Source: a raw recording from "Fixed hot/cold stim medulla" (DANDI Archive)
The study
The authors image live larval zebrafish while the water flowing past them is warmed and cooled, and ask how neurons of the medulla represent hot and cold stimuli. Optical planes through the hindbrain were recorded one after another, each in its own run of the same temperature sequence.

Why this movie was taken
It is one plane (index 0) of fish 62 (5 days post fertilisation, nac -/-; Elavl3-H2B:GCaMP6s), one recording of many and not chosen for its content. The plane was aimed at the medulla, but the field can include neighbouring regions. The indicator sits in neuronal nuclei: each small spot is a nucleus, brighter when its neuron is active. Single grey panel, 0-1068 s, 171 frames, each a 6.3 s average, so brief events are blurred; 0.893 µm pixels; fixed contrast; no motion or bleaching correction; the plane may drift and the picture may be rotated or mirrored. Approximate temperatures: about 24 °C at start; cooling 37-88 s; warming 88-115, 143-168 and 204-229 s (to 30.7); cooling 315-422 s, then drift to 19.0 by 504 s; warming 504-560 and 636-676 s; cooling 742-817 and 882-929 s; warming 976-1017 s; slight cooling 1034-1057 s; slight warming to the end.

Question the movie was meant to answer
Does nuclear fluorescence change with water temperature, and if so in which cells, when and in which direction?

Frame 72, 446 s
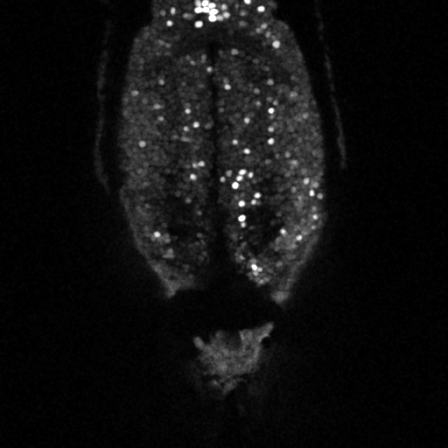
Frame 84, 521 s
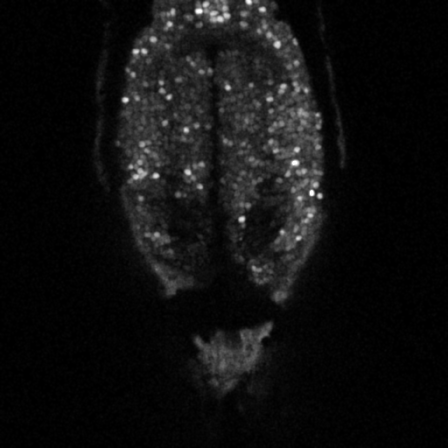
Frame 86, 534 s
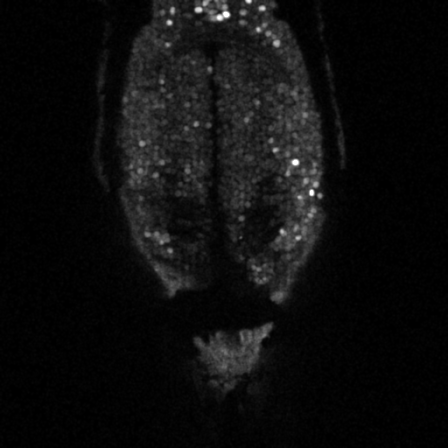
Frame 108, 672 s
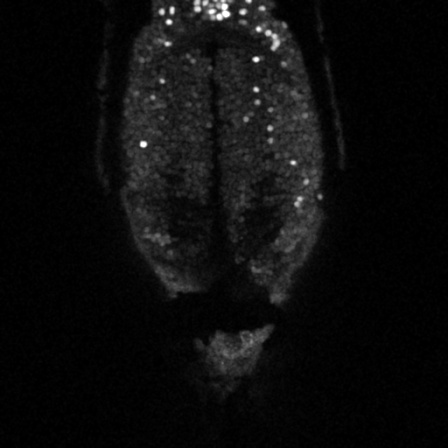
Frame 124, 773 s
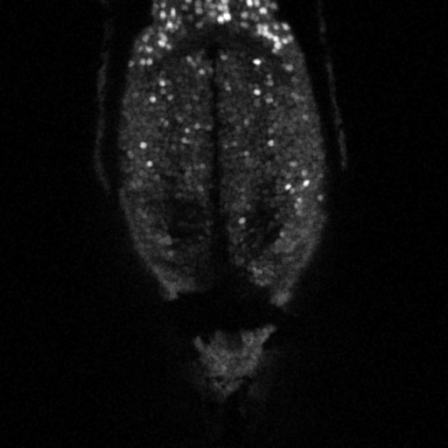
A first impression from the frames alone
A late cold neuron that joins after the row and outlasts it. Seen: this cell is not bright at 82-88, 427-452 or 911 s, when the row is already full. It becomes one of the brightest cells at 484 s and again at 942-980 s. At 515-521 s it is still bright although the row has collapsed; it is gone by 534 s and by 1005 s. Its immediate neighbour, bright at 427-452 and 911 s, is dimmer once it is on, so the order repeats over two cold periods. Inference: it may integrate time in the cold, or have a colder threshold near 19-20 °C; slow offset would suit an integrator. The first cooling may have been too short or too mild to recruit it. A small plane shift between two adjacent nuclei is the main rival, because the neighbour changes reciprocally.

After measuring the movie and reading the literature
A neighbouring neuron joins late in cold
One hindbrain neuron in one larval fish switched on strongly in two of three cold spells, later than its neighbours, but at a different temperature and after a different time in the cold each time, so it fits neither a simple cold timer nor a simple cold threshold.

A group of neurons beside the midline of this larva's hindbrain lights up when the water is cold. The first reader noticed one neuron in the other half that joins late and stays on longer. I asked whether it is a real second neuron and whether it acts as a cold timer. The decisive tests, varied cold durations and start temperatures, behaviour and a z-stack, are not available here.

The late start is seen in one cell of 358, in two of three cold periods. Two nuclei lie 6.3 µm apart. In the long cooling the early neighbour and the row are full by about 400 s, while the late cell stays near zero until 452 s and half-rises at 471 s. In the last cooling it half-rises at 926 s, about 24 s after the row. The early neighbour dims modestly but stays on. The longer stay fails to repeat: about 20 s in the first case, none in the second.

A plane shift is the main worry. In another fish a strikingly similar late start comes with a moving plane. The same texture test gives 0.017 here against 0.28 there, and texture shows no abrupt step at the onset frames. Some evidence points the other way: the score is slightly above zero, texture drifts a little, and two nearby cells fall by half at both onsets. Those cells recover while the late cell stays bright, so a shift is unlikely but not excluded. Averaging over 6.3 s cannot make delays of 24-73 s; the uncorrected raw motion, especially in depth, could contribute. Display clipping only flattens the plateau.

The simple timer and threshold both fail. At half-rise the cell had spent 65.5 s below 22 °C once and 17.5 s the other time, at 19.6 and 20.6 °C. Nor is it purely a cold cell: it flickers in warm water in 16 of 41 frames, against 1 and 4 in two cold cells. The coolings differ in starting point, 30.7 against about 24 °C, so thermal history or network state is possible. That is inference from two events.

None of five other movies gives a clean repeat. The record contains no such analysis, and the source paper was not found. The nearest paper opened describes delayed sustained cool neurons in mouse cortex, at sub-second latency. What is left as new is a delay of tens of seconds in one cell, with no mechanism shown. A useful caution is that thermal plane shifts in this dataset can imitate it.

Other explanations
1) Small or gradual plane shift. For: the global score is slightly above zero (CI 0.008-0.027), texture drifts a little within cold 2 (0.94 to 0.90), two neighbours dim at the switch, no z-stack exists, and the setup gives this artefact in fish 85. Against: no abrupt texture step, near-zero interaction, early cell stays on, and the dimmed neighbours recover while the late cell remains bright. About 15%.
2) Swim- or arousal-related cell. For: warm flicker shared with some cells (r up to 0.73 outside cold) and transient neighbour dips. Against: flicker correlates only 0.21 with overall activity. Not testable without behaviour. About 15%.
3) Pure duration integrator. Contradicted by 65.5 against 17.5 s, and by no outlasting in cold 3. About 5%.
4) Fixed colder threshold with tissue lag. Onset is at the colder temperature in the period with the slower drift, which a constant lag does not explain. About 5%.

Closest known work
PMC9946826 (opened, passages read) is nearest: mouse cortex two-photon, with short-latency transient and delayed sustained cool neurons. Same: early and later cold-driven cells together. Differs: sub-second latency, cortex, many cells, fast steps. Left as new: a delay of tens of seconds that differs between two coolings, in one hindbrain cell.
PMC10624821 (passages read): fly thermosensory ON responses; cites persistent and transient cold-receptor signals. No tens-of-seconds delay in the passages read.
PMC13171105 (passages read): mouse lamina I cold-selective projection neurons. Cold-driven central cells; no delayed recruitment in the passages read.
PMC8260785 (abstract only): slow pre-saccadic ramps in larval zebrafish hindbrain. Same region, slow rise; not thermal.

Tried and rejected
Search for the same pattern: 1 of 358 nuclei in the main movie; a looser criterion gave 3 of 373, the other two weak. No convincing mirror cell.
Fish 85 looked like a strong replication: cells on both sides of the midline beside its cold cluster turned on at about 471 s on a flat 18.3 °C plateau and again at about 961-967 s. Rejected because the plane moves: frames 75-80 match frames 10-14 and 153-157 (0.85 each) but not 67-72 (0.60), and the cells are on in those matching blocks.
Fish 94's 24 candidates rejected on the same ground (interaction 0.24).
A frame-by-frame texture coordinate was not sensitive (0.13-0.29 even in fish 85), so it is not used as evidence; its swing in cold 2 is partly built in by the choice of templates.
An idea that early cold silences the cell was dropped: its 9-frame quiet run at 402-452 s is the longest, but quiet runs of 6-7 frames also occur at 327-364, 584-616, 823-861 and 1011-1043 s.
An idea that a row dip precedes each onset was narrowed: in cold 2 the row does not dip before onset.
Shift scores for fish 62 index 4, 16 and 17 are small (about 0.04); their candidates were not followed further.

